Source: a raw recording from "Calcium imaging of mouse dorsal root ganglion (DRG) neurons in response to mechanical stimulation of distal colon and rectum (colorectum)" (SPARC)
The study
The authors keep T12 to S1 DRGs connected to the colorectum ex vivo in warm Krebs solution, stimulate the colorectum by distension, mucosal shear and then chemicals (acidic hypertonic solution, inflammatory soup), and image the ganglion neurons to map colorectal afferents.

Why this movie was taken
It is one of many recordings, made to characterise these afferents; it was not chosen for what it shows and may be uneventful. It shows the S1 DRG of a male mouse, 18 weeks, zymosan group. The stimulus, read from the file name, is fluid flow along the colorectal lining; onset times are not recorded. VGLUT2 sensory neurons express GCaMP6f (brighter when calcium rises); only a small share serve the colon. Top: widefield fluorescence, reduced in size. Bottom: same field, aligned, each spot's rise over baseline relative to its surroundings (black none, white 4%), lightly smoothed; it hides field-wide changes, and focus shifts, movement or debris can light it up. Rings or crescents there when tissue shifts are probably dust on the optics. 175 frames, one in 12 of 2100 kept, over about 35 s (timed from this mouse's other recordings), so brief events can be missed. Scale unknown.

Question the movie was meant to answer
Do any neurons in this ganglion change their calcium signal during mucosal shear, and if so, which and when?

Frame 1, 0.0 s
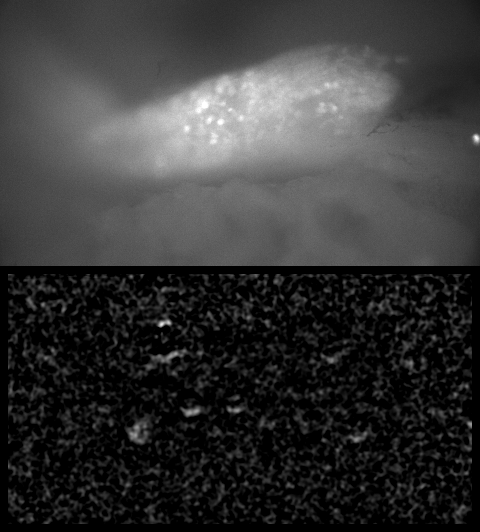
The S1 dorsal root ganglion holds the cell bodies of sensory neurons, each of whose single axon splits, one branch to the periphery and one to the spinal cord. Only a small share of these neurons supply the colorectum. When flow shears the mucosa, mechanically gated channels in sensitive endings should depolarise them. Spikes that reach the soma then open voltage-gated calcium channels, and GCaMP6f in VGLUT2 neurons brightens within a fraction of a second and fades more slowly. Zymosan is commonly used to inflame the colon and can sensitise such afferents, so this animal's neurons may respond more readily, though one recording cannot show that.

The ganglion now gives a resting picture. A cluster of bright round somata sits near its middle, with a smaller group toward the blunt end, among many dimmer or defocused cells. Their steady brightness reflects reporter level, resting calcium and depth, so it does not identify active neurons. None of these in-focus somata clearly stands out in the change map. The thin crescents, some beyond the ganglion, probably come from slight tissue shift past dust. A rounded patch at the lower margin, toward the tapering end, is broader than the sharp somata; it could be a deep, defocused active neuron or another shift effect, and its time course should help decide.

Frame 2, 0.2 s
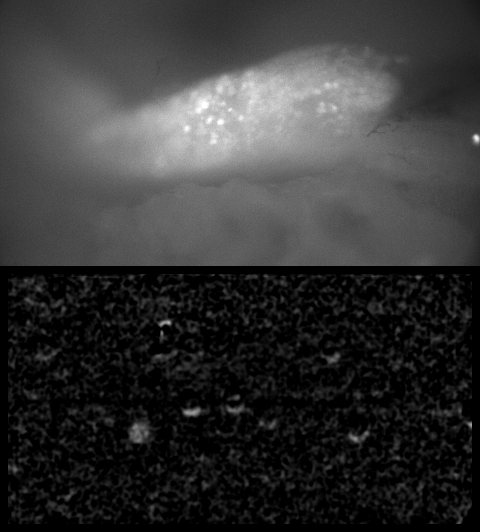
The sensory neurons show no new calcium response over this fifth of a second. The sharp somata in the central cluster and near the blunt end keep their brightness, and none stands out in the change map, so there is no sign yet of shear-evoked firing reaching these cell bodies.

The rounded patch at the lower margin, toward the tapering end, stays in place at about the same strength. It looks filled, unlike the crescents, which slightly favours a deep, defocused soma with calcium already raised when recording began. Persistence alone settles little: after a burst of spikes, calcium clearance and GCaMP6f decay usually take longer than this interval, but a small lasting displacement of tissue would persist too, as most of the crescents do. A fall toward baseline independent of the crescents would support a neuron; a change in step with them would point to movement.

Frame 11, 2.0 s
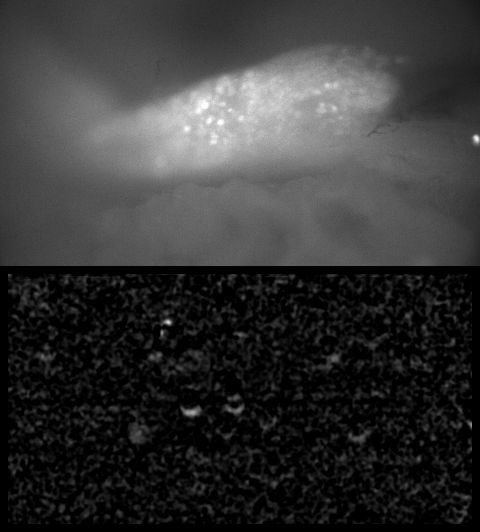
The rounded patch at the lower margin, toward the tapering end, is fading, as expected if a deep, defocused neuron is clearing calcium after firing. It holds at nearly 2% above its surroundings for about the first second, then falls to roughly half by 2.0 s, staying filled and in place. The plateau could mean that spikes were still arriving when recording began and stopped near 1.0 s. The two strongest crescents hold nearly steady and the ganglion shows no measurable displacement meanwhile, which favours a neuron over movement. The evidence is not clean, because some weaker crescents, including one below the blunt end, also dim somewhat, so a focus change could contribute.

If it is a neuron, pumps and exchangers are probably removing calcium while GCaMP6f releases what it bound. Its rise was not recorded, so nothing ties it to shear rather than spontaneous firing. The sharp somata of the central cluster and near the blunt end show no clear new response.

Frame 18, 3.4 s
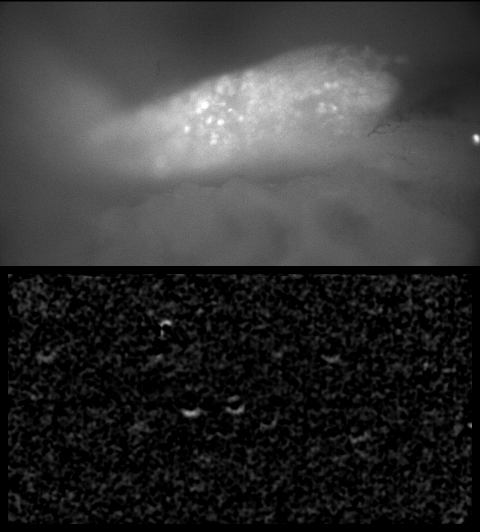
The candidate neuron at the lower margin, toward the tapering end, is still clearing calcium but has not finished. Its patch thins steadily through this interval until only about a quarter to a third of its starting strength is left, hard to tell from the background flicker. The fall that began near 1 s fits a single decay with a time constant of about two seconds. The ganglion itself starts to slide only from about 3.0 s, by roughly a quarter of a bright soma's width, and the two strongest crescents dim only slightly. Most of the fade therefore came before any displacement, which strengthens the reading of a deep soma recovering from earlier firing, with no sign of a second burst to refill it. It remains a candidate only: no distinct soma is visible at that spot in the widefield view, and a focus change could also fade a blurred patch.

If it is a neuron, such a slow fall fits calcium extrusion and uptake into stores, slowed by the cell's own buffering and GCaMP6f unbinding. The sharp somata in the central cluster and near the blunt end show no sustained rise, so no shear-evoked response is evident yet; whether flow has begun is unknown.

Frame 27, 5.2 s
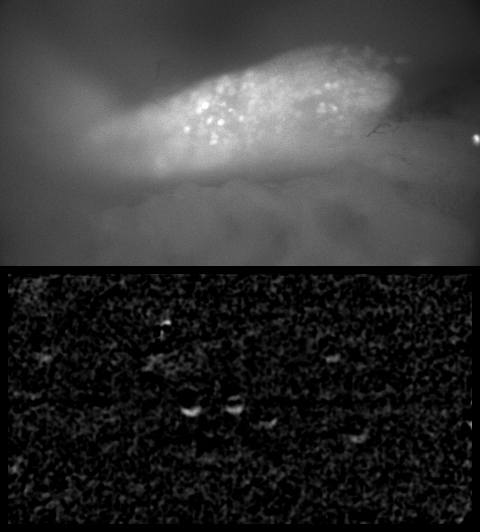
The ganglion is moving slightly rather than firing. It slides by about a third of a bright soma's width up to 3.8 s, holds there, then slips back to its starting position at about 4.8 s. The crescents near the central cluster dim and then strengthen with that movement, as do others, including one below the blunt end. A faint diffuse band also spreads along the upper margin toward the tapering end by 5.2 s. It is broad and follows the tissue edge, so a small shift or refocus explains it better than calcium entering one soma. Residual contraction of the attached colon or a push from perfusion could move the ganglion, but neither is visible, so this does not mark the start of shear.

The candidate neuron at the lower margin keeps sinking into the flicker and does not return when the ganglion slips back to the place where the patch was bright. That favours calcium having been cleared over a displacement artefact. The sharp somata of the central cluster and near the blunt end show no distinct rise, so no shear-evoked response is evident yet.

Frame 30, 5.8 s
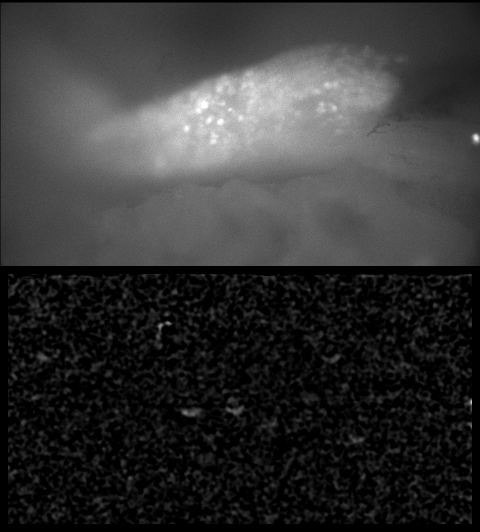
The ganglion is starting to slide away from its starting position, with no neuron visibly responding. It holds still until about 5.6 s and has moved by nearly half a bright soma's width by 5.8 s. The diffuse band along the upper margin toward the tapering end is still present at 5.4 s and has nearly gone by 5.6 s. The crescents weaken too, the strongest one beside the central cluster mostly between 5.6 and 5.8 s, and the whole field dims slightly, tissue outside the ganglion included. Losses this fast and this widespread support movement: calcium in large sensory somata usually clears more slowly, and separate cells need not recover together. A brief push or pull through the attached nerve, or a ripple in the bath, could do this, but the source is not visible.

The candidate neuron at the lower margin stays at baseline, so there is no sign of renewed firing. The sharp somata of the central cluster and near the blunt end show no distinct rise, leaving no evident shear response so far.

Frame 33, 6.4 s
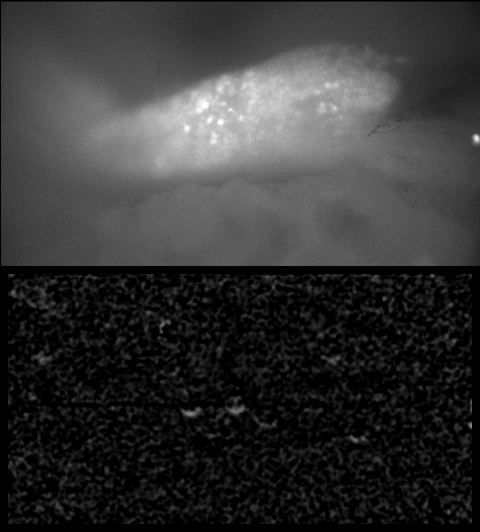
The ganglion is jolted out and most of the way back, and no neuron visibly responds. Its displacement peaks at 6.0 s, at most of a bright soma's width, then shrinks to about a quarter by 6.4 s. At 6.0 s a faint streak appears along part of the upper margin toward the tapering end, together with a sharp hook just outside the ganglion, where the widefield view shows a thin fibre rather than a cell. Both persist at 6.2 s; by 6.4 s the streak has gone and the hook is weak. That shared rise and loss within about 0.4 s fits displacement better than calcium entry. The two crescents below the central cluster are weaker at 6.0 s and recover as the hook fades, as expected if the tissue moves out and back.

Such small movements probably come from perfusion or pull through the attached nerve, and cannot date the shear. The candidate neuron at the lower margin stays at baseline, and the sharp somata in both groups show no sustained rise, so mechanical disturbance has not evoked detectable firing here.

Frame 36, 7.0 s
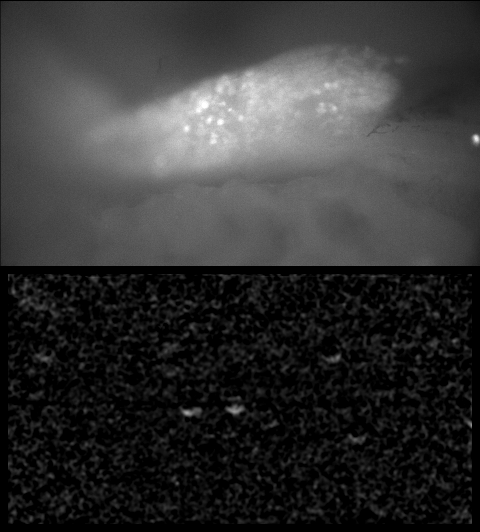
No sensory neuron visibly begins to respond; the ganglion sits more quietly after the last nudge, back within about a fifth of a bright soma's width of its starting position. The hook over the fibre outside the ganglion is gone by 6.6 s, while the two crescents below the central cluster recover towards the strength they had at the start.

A crescent among the blunt-end somata becomes somewhat better defined by 7.0 s. It lies between cells rather than filling one, and has a dark area above it, which fits tissue shifted past dust better than calcium filling a soma. Two very faint smudges beside the upper margin toward the tapering end appear at 6.8 and 7.0 s. They barely exceed the flicker and one falls just outside the tissue edge, so slight movement or focus change is the likelier cause.

The candidate neuron at the lower margin stays at baseline, with no second burst evident. There is still no identifiable shear response.

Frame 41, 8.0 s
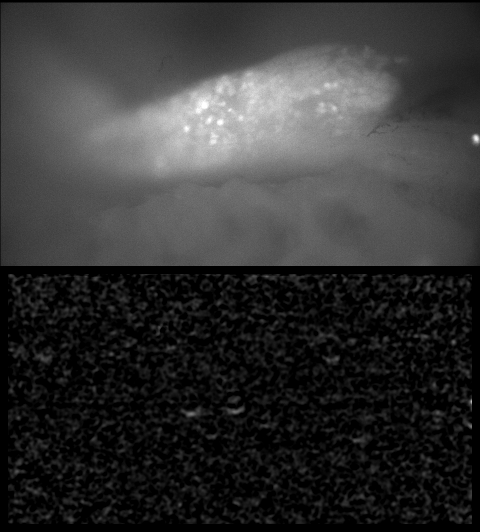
The ganglion begins a slow slide away from its starting position, and no sensory neuron visibly starts to respond. Displacement grows from about a fifth to nearly half of a bright soma's width between 7.2 and 8.0 s. The two crescents below the central cluster thin by about a third over this time and the one among the blunt-end somata by about a quarter, although all remain visible. Since these features lie far apart and weaken together, shared movement explains them better than several cells clearing calcium.

The outer smudge beside the upper margin, toward the tapering end, lasts until about 7.6 s, longer than a single flicker, then weakens by 8.0 s. It lies just off the tissue edge and peaks as the thin fibre beyond it changes shape and flashes in the change map, so bath motion or a small shift is the likelier cause. Fluid moving at the ganglion says nothing about flow in the colon.

The candidate neuron at the lower margin remains at baseline, and the sharp somata show no distinct rise, so there is still no identifiable shear response.

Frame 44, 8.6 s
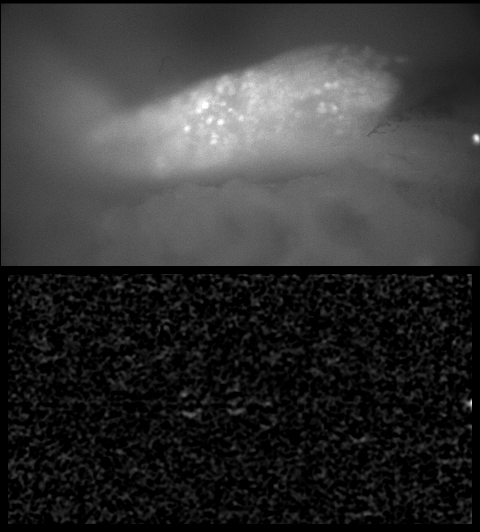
The ganglion keeps sliding slowly away from its starting position, by more than half of a bright soma's width at 8.6 s, and no sensory neuron shows a convincing calcium response. The two crescents below the central cluster persist but thin further, the one among the blunt-end somata weakens with them, and faint arcs still flicker over the thin fibre outside the ganglion.

One change deserves watching. From 8.4 s a small, weak spot appears close to a sharp soma at the tapering-end side of the central cluster, just above one crescent. A few spikes could raise somatic calcium this modestly. However, the neighbouring crescent also has an arc above it, so this spot is more likely the opposite side of a dust ring, or a bright cell edge displaced by movement. A rise that fills the soma and decays independently of the crescents would favour a neuron.

The candidate neuron at the lower margin remains at baseline.

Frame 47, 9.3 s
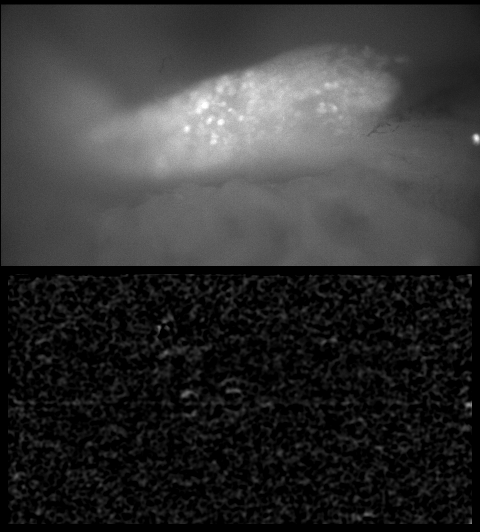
The ganglion is still sliding steadily the same way, now most of a bright soma's width from its starting position, and no neuron shows a convincing calcium response. Below the central cluster, both crescents fade between 8.6 and 9.1 s while an arc above each one strengthens. Two separate features swapping sides together fit tissue sliding past fixed dust; calcium entering two neurons would not be expected to produce that pairing.

This weakens the case for the small spot near the soma at the tapering-end side of the cluster. It brightens but spreads into a cap, in step with its neighbour's arc. Because it overlaps that soma, a small calcium rise could still be hidden beneath it; a rise that outlasts the arcs would reveal one.

The thin fibre outside the ganglion also flashes more strongly, and a faint streak returns at the nearby upper margin by 9.3 s, again consistent with movement. The candidate neuron at the lower margin remains at baseline, leaving no identifiable shear response.

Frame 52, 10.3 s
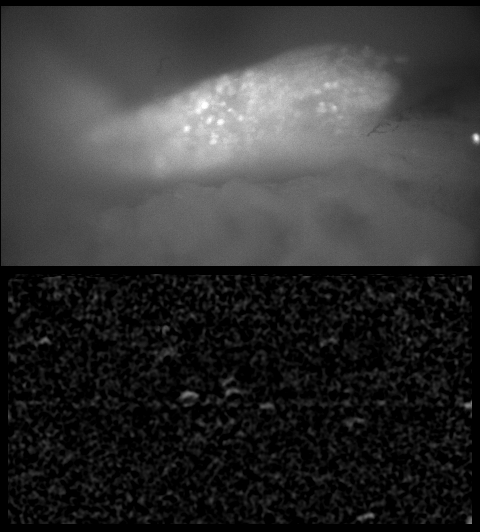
The ganglion slides on to slightly more than a bright soma's width from its starting position, with one soma now worth watching. New arcs appear together by 9.5 s, including ones in the surroundings well beyond the ganglion, and then hold. Arcs with no neurons beneath them fit a shared shift past dust, not calcium entry.

The cap over the soma at the tapering-end side of the central cluster behaves slightly differently. It strengthens through 9.9 s, and its hollow underside partly fills by 10.1 to 10.3 s, while its neighbour's paired arcs do not grow. Calcium entering that soma during a few spikes could add such a signal. However, the patch is broader than the soma, keeps its arched top, and the soma does not visibly brighten in the widefield view, so movement or refocusing remains likelier. Decay while the other arcs persist would support a neuron.

The candidate neuron at the lower margin stays at baseline, so no shear response is established.

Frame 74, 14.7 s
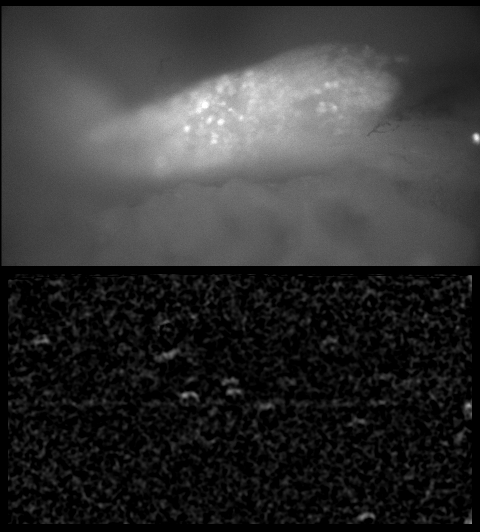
One compact spot near the central cluster is now a better neuronal candidate than the arcs, while the ganglion, which stopped sliding by about 10.7 s, is held steadily displaced. The spot lies at the cluster's tapering-end edge, just above the capped soma and close to a small, dim cell, and is about as wide as the sharp somata. Faint at 12.5 s and again weak near 13 s, it is raised by 2 to 3% at its centre through 13.5 to 14.3 s, then weak by 14.7 s, while the neighbouring arcs change little. Several successive samples show it, so it is not a single flicker, and the held position makes a passing nudge of a bright cell edge less likely. A few spikes could admit a small calcium load of this size. No cell there visibly brightens in the widefield view, so it stays a candidate; a stronger rise at that spot would strengthen the case.

The capped soma looks less neuronal: its underside hollows again while the arch persists with its neighbours, as expected from dust. Flashes around the outer fibre and a returning upper-margin streak indicate continued small movement. The candidate neuron at the lower margin stays at baseline, so no shear response is established.

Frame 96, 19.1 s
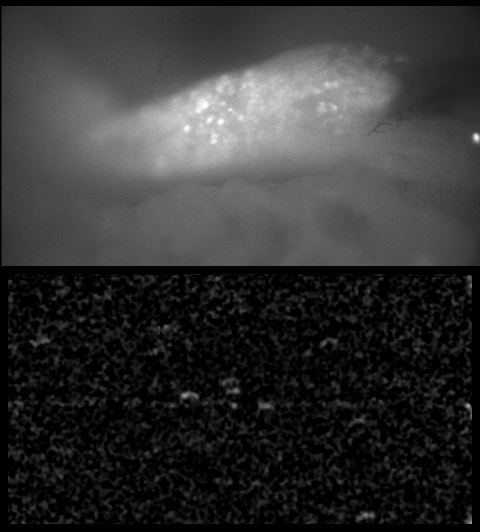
A small neuron at the tapering-end edge of the central cluster is now probably firing; it is the best candidate so far. The compact spot just above the capped soma rises again in the same place. It is raised at 15.1 to 15.3 s, dips slightly, then climbs over about half a second to its peak at 16.1 to 16.5 s, about 5 to 7% at its centre, and is gone by about 17.5 s. Taken with the weaker rise near 13.9 s, this looks like roughly four seconds of uneven, low-rate firing that ends in a stronger burst, rather than isolated flashes. The spot is round, filled and soma-sized, and the neighbouring arcs do not brighten with it, so whole-tissue displacement explains it poorly. The final fall, mostly within half a second, suits a small cell with GCaMP6f.

No soma is obvious at that spot in the widefield view, so a drifting particle or local nudge remains possible, although the spot keeps its place throughout. Without a known onset, shear-evoked and spontaneous firing cannot be separated.

The upper-margin streak largely fades while the arcs persist, so the ganglion stays displaced but moves less. The earlier candidate at the lower margin remains at baseline.

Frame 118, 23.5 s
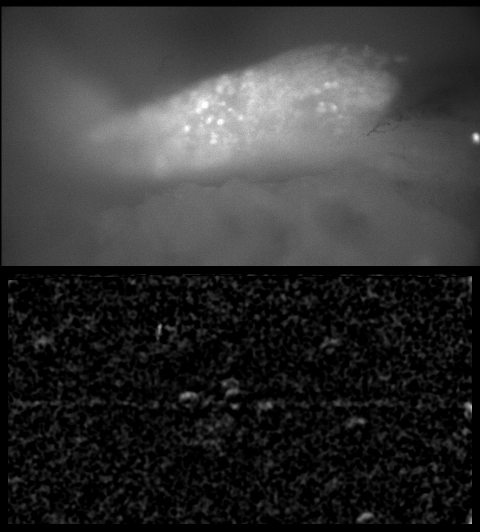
A second compact spot, at the lower, blunt-end edge of the central cluster, could be another neuron firing, but it is less convincing than the first. It is faint at 19.1 s, brightest at 19.9 to 20.7 s at about 5% at its centre, drops by about 21.5 s, brightens again more weakly near 22.3 s and is nearly gone by 23.5 s. It is filled and soma-sized, and its dip and return while the arcs just above hardly change would fit two bursts of spikes, each followed by pumping of calcium out of the cell.

The evidence is not clean. The ganglion slides a little further from its starting position between about 18.7 and 20.3 s, just as the spot appears, and stays there for most of the spot's life. By 23.5 s the remnant is a crescent facing the arc above, so part of the signal is probably a dust ring. The spot also lies close to a faint line across the whole field, probably from the camera, and no soma visibly brightens in the widefield view.

The earlier candidate above the capped soma does not flash again. A faint haze below the cluster, clearest late in this interval, is too diffuse to assign to a neuron. Without a known onset, shear cannot be separated from spontaneous firing.

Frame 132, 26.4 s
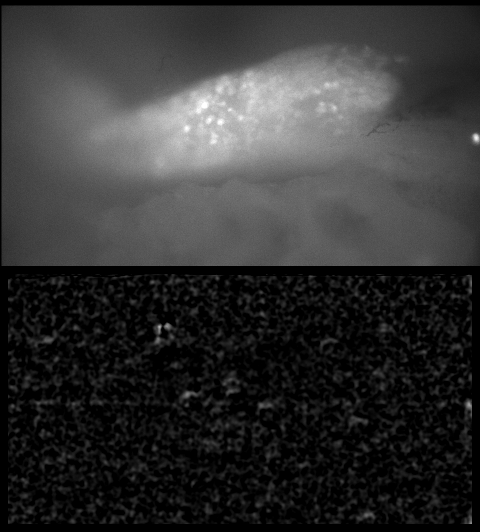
The ganglion is probably easing back toward its starting position, and no new neuron shows a convincing calcium rise. The arcs around the central cluster hold through about 24.9 s, then thin by 26.4 s, as does an arc in the surrounding tissue well beyond the ganglion. Weakening at sites with and without neurons beneath them fits shared movement better than calcium clearance.

The haze below the cluster, which I could not assign, stays visible until about 24.9 s and is largely lost by 25.9 s, slightly ahead of most of the arc weakening. One or more deep, scattered-light neurons clearing calcium over a few seconds could do this, but with no clear soma and such close timing, a focus change is at least as likely.

The remnant of the second candidate is lost soon after 23.5 s, just as the ganglion starts back, which again ties that spot partly to movement. Neither compact spot lights up again, so each remains one episode of about four seconds, with no further firing that would strengthen a shear response. Flicker over the outer fibre shows that small movements continue.

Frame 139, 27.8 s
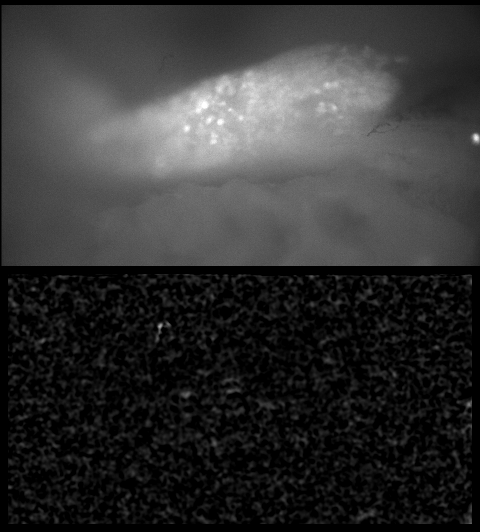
The ganglion is probably moving closer to its baseline position, and no sensory neuron shows a convincing new calcium rise. The arcs hold until about 27.6 s, then several weaken together by 27.8 s, including ones in the surrounding tissue well beyond the ganglion. Loss within about 0.2 s at sites with and without neurons fits shared movement better than cells pumping out calcium at their own pace.

The capped soma is the one ambiguous site: its arch thickens around 26.8 to 27.0 s, then shrinks to a small weak spot by 27.8 s. A small calcium load from a few spikes could contribute, but its fall coincides with that of distant arcs and the soma does not visibly brighten, so movement remains likelier.

A faint haze reappears below the cluster around 27.0 to 27.6 s and is lost by 27.8 s. That timing further favours a focus change over deep neurons clearing calcium. The two compact candidates do not flash again, so no shear response is established.

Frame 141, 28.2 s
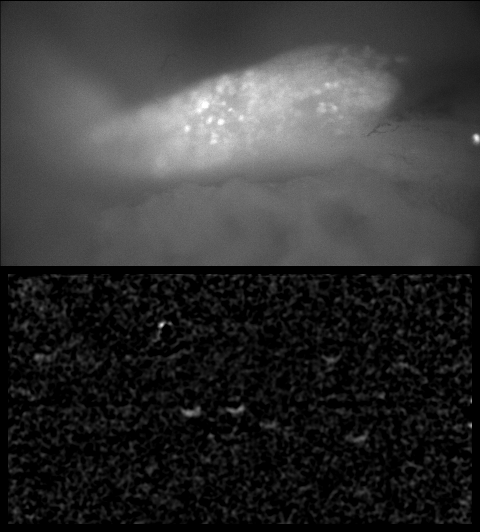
The ganglion has returned abruptly to near the position it held early in the recording, and no neuron shows a convincing calcium rise. It moves by most of a bright soma's width, largely within the 0.2 s after 27.8 s. The arcs above the two sites near the central cluster vanish and crescents appear below them, then strengthen by 28.2 s. Others join them among the blunt-end somata, below the blunt end and beyond the tapering end. The whole field also brightens by up to about 1%, including areas outside the ganglion, so a change in position or focus explains it better than many neurons firing together; calcium entering separate neurons would not swap sides of dust rings together.

The reversal weakens the case for the capped soma again: its remaining spot is gone by 28.0 s, whereas calcium in a sensory soma would usually fade more slowly. The upper-margin streak rises at 28.0 s and thins by 28.2 s, a passing edge shift. A pull through the attached nerve or perfusion could cause this, but cannot date the shear. The compact candidates and the lower-margin candidate stay quiet.

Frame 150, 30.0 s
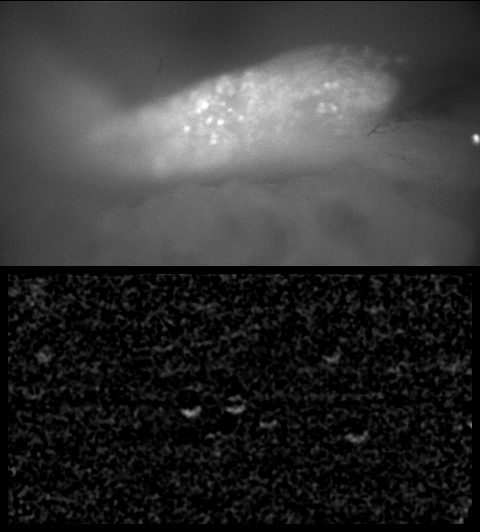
The ganglion is probably now held near the side it occupied early in the recording, and no sensory neuron shows a convincing calcium rise. The crescents below the central cluster, among the blunt-end somata and below the blunt end all hold almost unchanged for nearly two seconds. Sites with and without clear neurons under them stay steady together, which fits a held displacement better than calcium, which should clear at each cell's own pace. The fibre outside the ganglion changes shape as its flash fades by 28.8 s, so the bath is probably still moving around it.

From 28.6 s a thin arc persists above the blunt-end-side crescent, so both edges of one ring now show together. That weakens the second candidate, whose remnant formed a similar pair nearby. A faint broken arc below the cluster from about 29.4 s is barely above flicker and not soma-shaped. The compact spot above the capped soma and the lower-margin candidate stay quiet, so there is still no established shear response.

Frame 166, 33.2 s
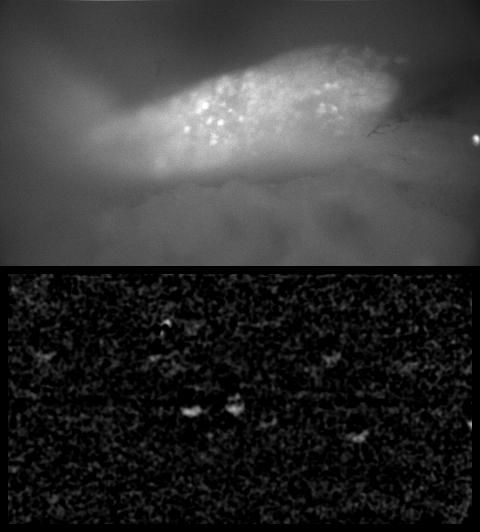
The ganglion settles fully into its starting position by about 31 s, with only slight nudges after that, and no sensory neuron shows a convincing calcium rise. The crescents among the blunt-end somata, below the blunt end and beyond the tapering end persist with only small fluctuations. The thin fibre outside the ganglion begins to flash again around 32.2 s, clearly by 32.6 s, and looks fainter in the widefield view by 33.2 s. A weak streak along the nearby upper margin accompanies it and has mostly gone by 33.2 s. Bath motion or a pull through the nerve would explain this shared timing better than calcium entry.

The two crescents below the central cluster look thicker by 33.2 s, and the blunt-end-side one fills in somewhat, close to the second candidate. A small calcium load there is possible, but its neighbour thickens too and its upper arc remains, so a slight shift or refocus is likelier. The compact spot above the capped soma and the lower-margin candidate stay quiet, leaving no established shear response.

